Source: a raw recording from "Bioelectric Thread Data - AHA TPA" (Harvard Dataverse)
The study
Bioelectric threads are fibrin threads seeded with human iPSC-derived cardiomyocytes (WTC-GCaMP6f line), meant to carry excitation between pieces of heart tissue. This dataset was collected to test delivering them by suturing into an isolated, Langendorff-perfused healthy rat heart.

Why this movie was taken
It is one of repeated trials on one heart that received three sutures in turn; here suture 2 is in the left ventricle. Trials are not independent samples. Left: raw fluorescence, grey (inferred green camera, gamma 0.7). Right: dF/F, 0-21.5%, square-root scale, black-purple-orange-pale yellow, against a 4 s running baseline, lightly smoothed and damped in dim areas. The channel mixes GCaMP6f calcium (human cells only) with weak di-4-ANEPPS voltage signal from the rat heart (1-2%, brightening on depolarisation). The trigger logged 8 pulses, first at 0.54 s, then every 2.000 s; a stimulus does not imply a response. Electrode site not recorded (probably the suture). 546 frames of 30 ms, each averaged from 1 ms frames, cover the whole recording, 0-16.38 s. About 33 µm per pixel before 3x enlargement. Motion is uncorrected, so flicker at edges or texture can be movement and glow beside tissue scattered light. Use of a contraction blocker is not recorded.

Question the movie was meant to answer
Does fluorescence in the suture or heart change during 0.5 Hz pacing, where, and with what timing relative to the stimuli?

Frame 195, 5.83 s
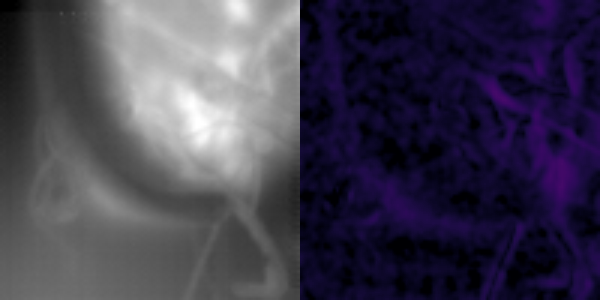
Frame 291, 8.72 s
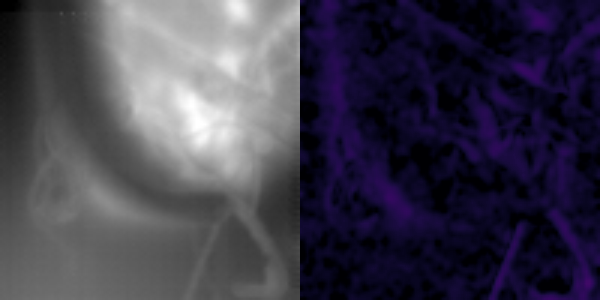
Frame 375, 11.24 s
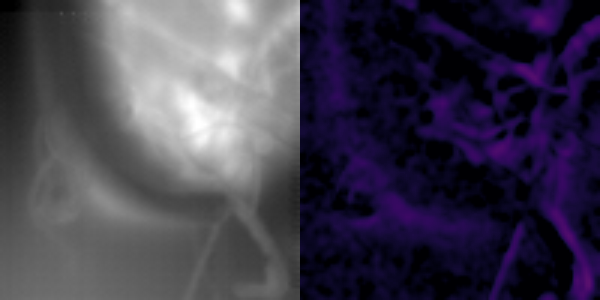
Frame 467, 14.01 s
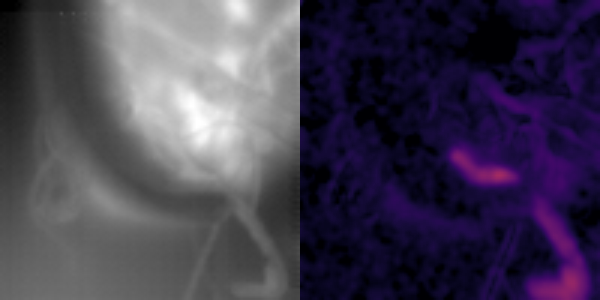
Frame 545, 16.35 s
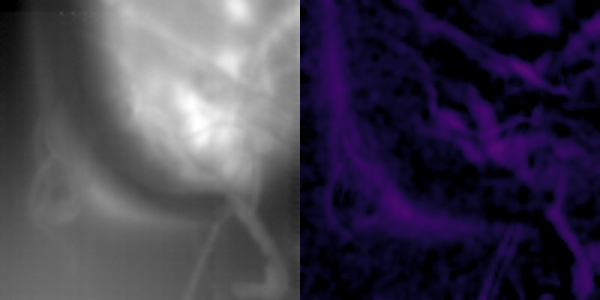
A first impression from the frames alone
A wall spot lights alone and stays dark when the main thread fires. A compact spot is clear at 10.73 s and only a faint residue remains at 11.21-11.24 s, while the bent strand and kinked segment show nothing similar. At 13.52 s those segments fire strongly and no matching spot appears at the earlier site. If the spot is calcium in buried human cells, the implanted cells are split into at least two electrically separate groups. A break would defeat a thread meant to carry excitation. The rise began in the frame just before the 10.54 s pulse, so capture is unlikely unless the clocks are offset by a frame or two.

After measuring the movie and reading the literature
Implanted cell spot fires apart from the thread
In one rat heart stitched with a thread of human heart cells, a tiny spot in the heart wall flashed by itself once in each of four of six recordings and did not flash in any of the eight instances when the visible thread fired, so at least some implanted cells were not working together with the thread.

Untested first: no histology, 1 ms traces, host-only channel or second heart was available. That the cells are human, and that suturing broke them off, are inferences.

The first reader saw a spot in the heart wall light up while the suture thread was quiet, then stay dark when the thread fired. Both halves hold. In the raw panel the spot brightens by about 3%, 39 SDs of the quiet frames just before it but nearer 14 of whole-movie noise. Its half-width, 0.54 s, outlasts the 0.33 s host beat, and it stays put within about 2 pixels. The running baseline and smoothing cannot have made it; 30 ms averaging limits only its fine timing.

The same spot fires alone in 4 of 6 movies (014, 015, 017, unpaced 011) and is silent in 016 and 012. The 011 case was the doubtful one: the field had moved and motion was strong. Local registration predicts the site where it was found, and the spot matches the 015 spot in shape, r=0.92.

The thread fired 8 times; the spot responded 0 of 8 times. It fired 4 times; the thread responded 0 of 4 times. These counts still allow a response in up to 31% and 53% of events. So the spot is not reliably driven by the thread, which is narrower than 'electrically severed'. A weak or blocked bridge would look the same.

A second spot, 0.26 mm away, gives 8 events by threshold, 10 with two smaller ones, all peaking with the thread quiet. One overlaps the start of a thread event, so its independence is less clean. The kinked segment is mostly coupled: 7 of 8 thread events at one point, 5 of 8 at another.

Pacing is not the trigger. One onset lies within a frame of a pulse; two fall 1.13 and 1.17 s after one, and one comes with no pacing.

The best reading is a small cluster of living human cardiomyocytes in the wall, beating slowly by itself. The record lists 'cell shearing from thread during suturing' as a challenge and calls the thread conductive, which makes stripping plausible. Nearest opened work is Filice 2020, with two graft regions uncoupled from host and each other; Gerbin 2015 reports a patch with separately firing sub-regions. Only the sutured-thread setting is new. No paper for the dataset was found.

Spot onsets tend to follow host beats (combined p=0.002), but a less biased measure gives p=0.15 and 0.07, and the test was post hoc.

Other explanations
1) Motion or edge flicker. Against: 0.5 s FWHM spans more than one 0.33 s beat; fixed position; highest contrast of 1,880 wall pixels in 4 of 4 events; contrast elsewhere in time at most 0.0021. For: 011 has large motion around that time and the centroid wobbles by about 2 px. 3%.
2) Drifting debris or bubble. Against: fixed site, same rise and decay in four files. Under 1%.
3) Processing artefact (4 s baseline, smoothing, 30 ms averaging, lossy video). Against: measured in the raw panel with no running baseline in the ratio. The dF/F panel can make false dark spots, and site B is dark in my 017 A-event map because of the reference frames chosen. 1%.
4) Rat focal calcium or voltage event. Against: stays local, beat train unchanged in 014, far longer than the host upstroke. Not testable without a host-only channel. 5%.
5) Pulse capture of A. One of 4 onsets is within a frame of a pulse; the other 3 are not. 4% for that single event.
6) Intact but weakly coupled or blocked bridge between thread and A. Not excluded, about 25%; it is a form of functional separation, not a physical break.

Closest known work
NEAREST: PMC7523067 (Filice 2020; opened at passages). Human ESC-cardiomyocyte grafts with GCaMP3 in guinea pig hearts; a figure caption reports two graft regions uncoupled from the host and from each other. Same: separate graft islands firing independently, shown by a graft-only calcium reporter. Differs: injected cells, injured hearts, 2 weeks after transplantation, no thread.
PMC4498815 (opened at passages): one epicardial patch on a rat heart had sub-regions of distinct GCaMP3 activation, put down to likely fragmentation during or after implantation. Differs: patch, 4 weeks, infarcted heart.
PMC6004416 (opened at passages): human PSC-cardiomyocytes on fibrin microthreads conduct at 3.7-24 cm/s in vitro; delivery to the heart not studied.
PMC5003011 (opened at one passage): hMSC-seeded fibrin sutures in infarcted hearts; non-excitable cells.
PMC12900431 (opened at passages): phase resetting of hiPSC-cardiomyocyte spheroids and parasystole; relevant only to the novel case.
LEFT AS NEW: only the setting, a sutured fibrin thread imaged in the same preparation as its separate spot, with 0 of 8 co-firing.

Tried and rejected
Pulse-locking: none for A (n=3, p=0.63) or B (n=9, p=0.88). Travelling debris and motion: not supported. Misidentified site in 011: checked by local registration and it matches. Refractoriness as the reason for 0 of 8: unlikely, since A misses both thread events of 016 without having fired. Beat-phase clustering of A at p=0.04 rose to 0.17-0.21 without template subtraction. One double-exponential fit gave an unusable decay. One script failed on a syntax error.

